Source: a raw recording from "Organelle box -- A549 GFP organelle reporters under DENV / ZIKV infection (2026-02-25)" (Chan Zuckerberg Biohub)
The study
Live human lung adenocarcinoma cells (A549), each well carrying one GFP-tagged organelle marker, are imaged in 3D every 6 h on a spinning-disk confocal, in two uninfected wells, one dengue-infected well and one Zika-infected well.

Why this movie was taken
It is one of many fields collected to compare organelle markers with and without virus; nobody chose it for what it shows, and it may be uneventful. This is one of 9 dengue fields from well C1; fields of one well may overlap and are not independent replicates. Left: GFP-tagged EDC4, a marker for P-bodies, in grey. Right: the same field in label-free phase, one plane. No channel reports which cells are infected. There are only 4 frames, at 0, 6, 12 and 18 h after the first; filming began a few hours after virus was added, dose not given. Cells can move, divide or detach unseen between frames. 0.352 µm per pixel. GFP is a maximum projection that may not span the cells' whole depth, reduced in size, with fixed contrast and gamma 0.7; the brightest parts can saturate. Bleaching, drift and focus are not corrected.

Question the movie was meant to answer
Do the EDC4 signal and the cells' number, shape or appearance change over 18 h in a dengue-exposed well, and if so, how?

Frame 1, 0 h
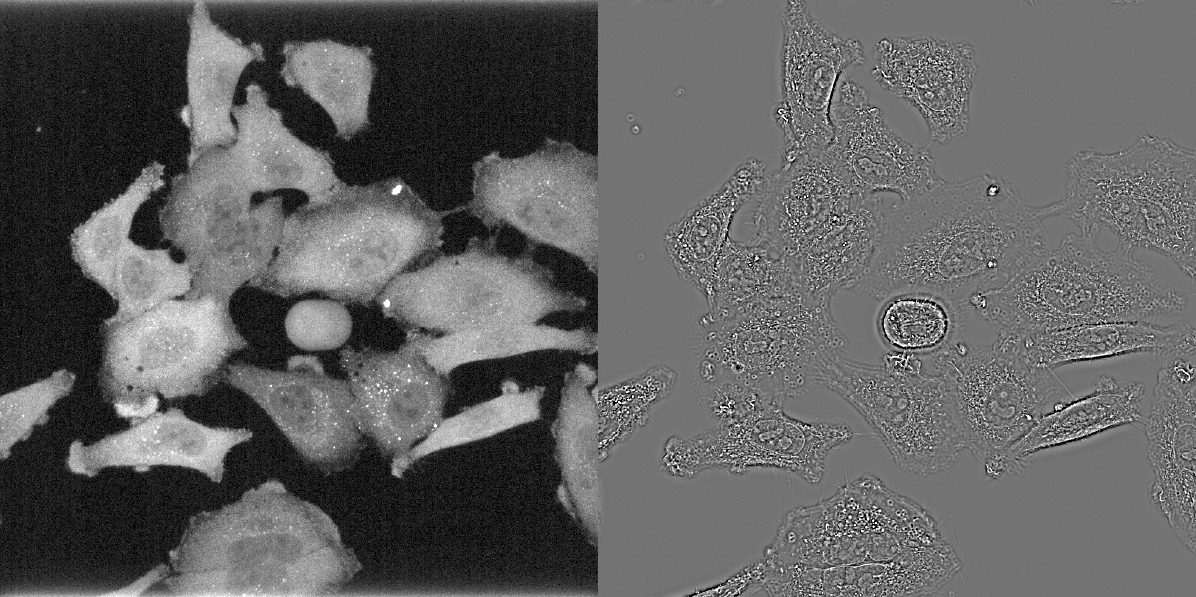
These A549 lung carcinoma cells carry GFP-tagged EDC4, a scaffold thought to recruit the decapping enzyme DCP2 and its regulators for mRNA decay (PMC13103063). Most EDC4 is dissolved in the cytoplasm, and part of it condenses with untranslated mRNA into P-bodies, so puncta number and brightness report the balance between the two pools. Dengue's RNA genome is translated and copied at ER membranes. In other work, dengue and West Nile viruses inhibit P-bodies, although yellow fever virus is listed as making them accumulate (PMC6513825), and a viral RNA fragment stalls the exonuclease XRN1. The experiment can test whether EDC4 redistributes and whether cells survive, though not which cells are infected.

A few hours after exposure, the cells look healthy: some twenty, sparse to loosely clustered, most spread and attached, with intact nuclei and nucleoli in phase. EDC4 fills the cytoplasm and is weaker in most nuclei, with small P-bodies that vary widely: one spread cell below the rounded one holds dozens, while several neighbours show few. This probably reflects differing expression, cell cycle or stress, and cannot be assigned to virus. The rounded cell has smooth EDC4 with no puncta or nuclear outline; it is probably in mitosis, when P-bodies are known to dissolve (PMC3534667), although a detaching cell could also round up. The large, very bright patches at some cell edges are more likely blebs or debris than P-bodies.

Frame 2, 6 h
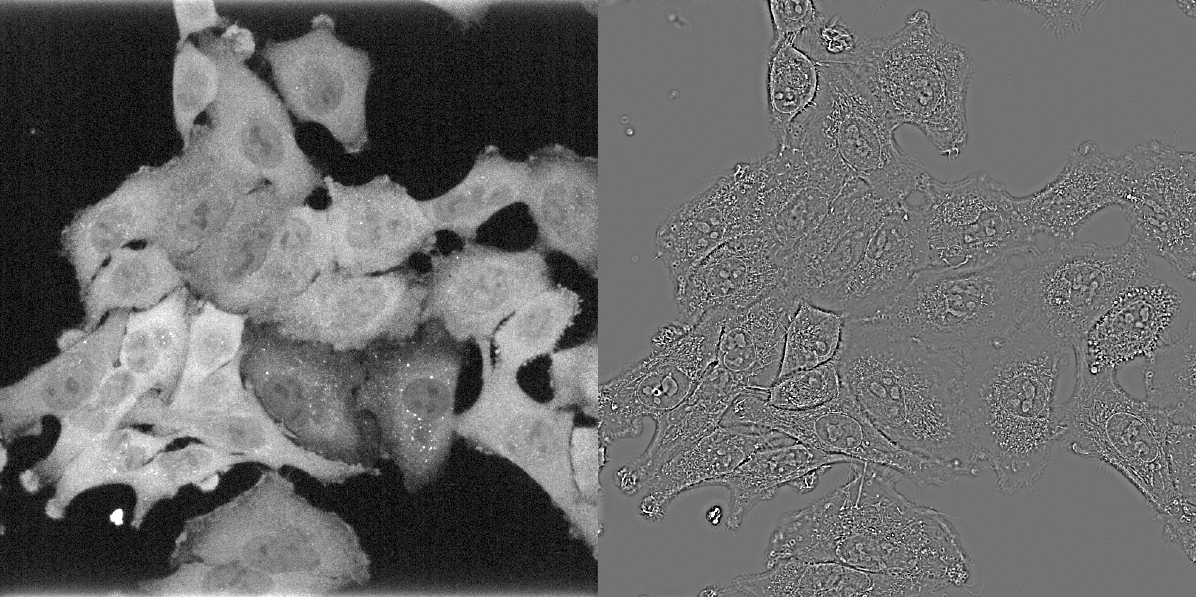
The population is still growing and closing its gaps: roughly thirty cells now occupy the field, against about twenty, and they cover about 60% of it instead of just under half. The lower-left cluster went from a few cells to a crowd of small ones, through division, migration or both. The rounded cell is gone and spread cells cover its place, which fits a completed mitosis, though no daughter pair can be traced across six hours.

P-bodies persist, though they are spread thinner: the field holds about as many bright puncta as before, roughly 220, but over a third more cell area and half as many cells again. Growth and flattening could produce that without any loss specific to virus. Two neighbouring cells near the centre, probably the same punctate pair as before, keep clear puncta. Their diffuse EDC4 is dimmer than their neighbours' but has hardly changed since the first frame, so they look like low expressers rather than cells that moved EDC4 into P-bodies or lost it by flattening. Most others remain mainly diffuse. One cell at the right has a coarse, beaded margin in phase, perhaps blebbing or re-spreading, but its EDC4 stays intact. Dengue may still be early, or few cells infected; neither can be read here.

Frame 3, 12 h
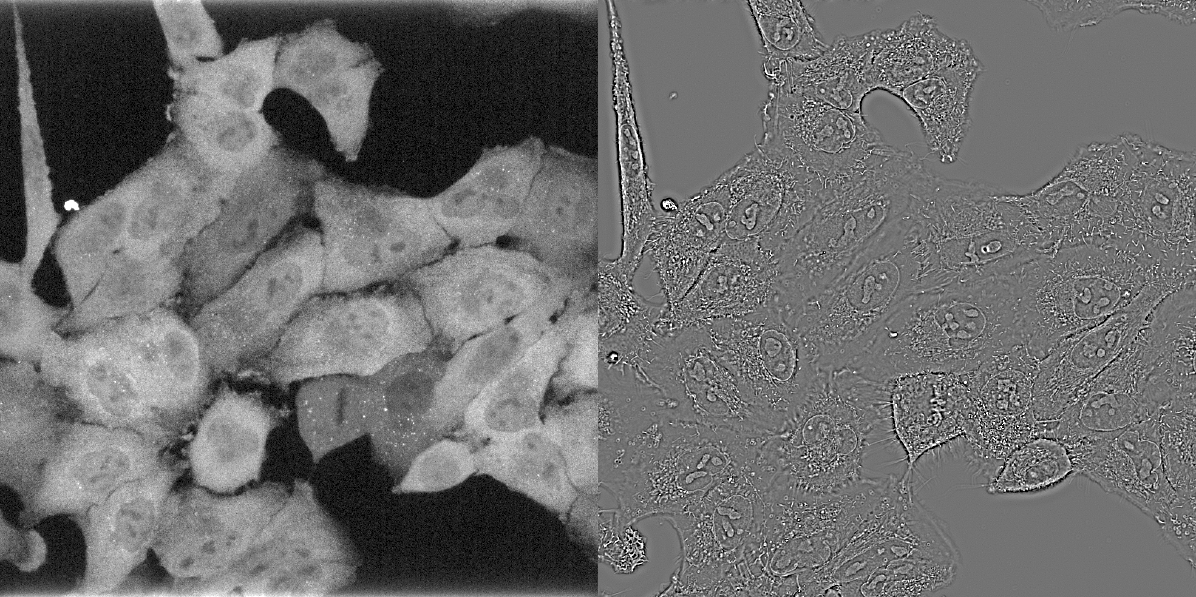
The sheet is still dividing, and one of the dim central cells is caught in mitosis. It has pulled in its edges, leaving retraction fibres, and has lost its nuclear outline and nucleoli; across it lies a straight bar about 13 µm long that excludes EDC4 and carries dense, chromosome-like texture in phase, which fits a metaphase plate seen edge-on. Unusually, it still shows several bright EDC4 puncta, although P-bodies disperse at mitosis in other human cells (PMC3534667); incomplete dissolution is possible. Its dim, punctate neighbour is in interphase.

Cell number is slightly higher, in the mid-thirties, and the crowded lower-left cluster has given way to broader, flatter cells, whether its members spread or others moved in. The cell curving around the gap at the top now has two neighbouring nuclei, suggesting a recent division, though a binucleate cell is possible. No beaded margin remains at the right, so that state was probably temporary. A compact lower-left cell has smooth EDC4 and a nuclear outline, so it is partly retracted rather than dividing.

Bright P-bodies have become sparser across the field, about half as many as six hours ago, while diffuse EDC4 fell by less than a tenth. P-bodies may be dissolving or shrinking as the culture crowds and spreads; bleaching could also push faint ones out of view. None of this is specific to dengue.

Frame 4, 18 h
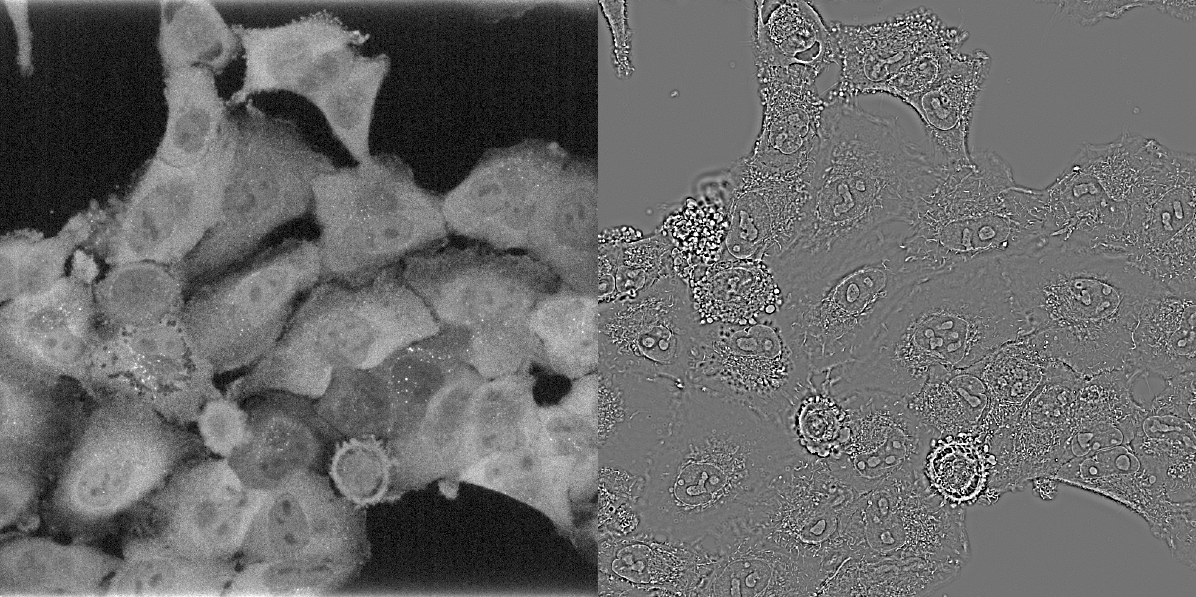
Several cells are now visibly stressed, and some may be dying, while most of the sheet stays spread with intact nuclei and nucleoli. At the left, one cell has become a grape-like mass of coarse vesicles in phase with little coherent EDC4, which fits apoptotic blebbing and break-up. Its neighbour is ringed by blebs or vesicles, with dim, smooth EDC4. The cell below keeps its nucleus but contains round EDC4-free holes, probably vacuoles or lipid droplets, and a cluster of bright P-bodies. Stress that stalls translation can enlarge P-bodies, and this is opposite to the inhibition reported for dengue (PMC6513825).

Two further cells have rounded up with blebbed margins, one of them where the compact cell sat six hours ago, so that cell has probably contracted further. The other keeps a nucleus-like outline, favouring retraction or detachment over metaphase. The group curving around the gap at the top has also acquired a beaded edge, with its nuclei intact.

Division continues alongside the damage: three dim cells with interphase nuclei now lie where two lay before, which fits the metaphase cell having completed division, though the daughters cannot be traced. One keeps bright puncta; the other two have fainter ones.

Bright P-bodies stay as sparse as at the previous time point, apart from such single cells. The damage could be late dengue cytopathology, but crowding or ordinary death remains possible without an infection marker.

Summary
EDC4 holds the mRNA-decapping machinery together and moves between a dissolved cytoplasmic pool and P-bodies, where it condenses with untranslated mRNA. Throughout the movie most EDC4-GFP stayed diffuse, with P-body content varying from cell to cell. At 0 h about twenty cells were mostly spread, and one smooth, rounded cell without puncta was probably mitotic. By 6 h about thirty cells had closed many gaps, through division, migration or both, and one cell had a beaded margin. At 12 h, with about thirty-five cells, a dim central cell showed an EDC4-free bar that fits a metaphase plate, and bright P-bodies had become sparser across the field. By 18 h three dim interphase cells lay where two had been, consistent with that division finishing. Most cells were still spread with intact nuclei, but one had become a mass of vesicles, probably dying. A neighbour was ringed by blebs or vesicles, another had EDC4-free holes and clustered bright P-bodies, and two more had rounded up with blebs.

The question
The movie answers this partly. Cell number rose from about 22 to 32 by 6 h and 35 by 12 h, then showed no obvious loss, and the cells went from covering about half the field to nearly three quarters. Clear damage appeared in a few cells, only at 18 h. Bright P-bodies fell from about 12 to 4 per 1000 µm² of cell, mostly between 6 and 12 h, while diffuse EDC4 fell by about a fifth. The fall is not specific to dengue: it was 67 to 79% in this and two other dengue fields and 45 to 75% in three fields from two uninfected wells, including one whose diffuse signal did not fall. Crowding, flattening or culture age is therefore more likely, with some contribution from bleaching. Each of the three dengue fields held a compact vesicle mass at 18 h and none of the three uninfected fields did, which hints at virus-linked death, but the dengue fields share one well and infected cells are unmarked, so cause is not shown.

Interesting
1. The metaphase cell at 12 h kept bright EDC4 puncta, whereas P-bodies, including those marked by EDC4 (Hedls), are reported to disappear in mitosis (PMC3534667), and a metaphase cell in an uninfected field had none. Dissolution may be incomplete in this cell, or its low diffuse signal may reveal remnants; it is a single cell. Imaging every few minutes with a DNA dye and DCP1A would test it.

2. At 18 h the cell with EDC4-free holes also has clustered bright P-bodies. Stalled translation could be feeding mRNA into P-bodies while vacuoles or lipid droplets form, or vacuoles may simply crowd existing ones together. The association is clear, the cause is a guess: a few such holes were already present in another cell at 0 h. Staining for DCP1A, G3BP1, lipid and viral NS3 or dsRNA would separate P-bodies, stress granules and infection.

3. Damaged cells at 18 h adjoin one another at the left. This could be local viral spread, signals from dying cells or chance; confidence is low. A live infection reporter with a caspase dye, compared with uninfected wells, would distinguish these.

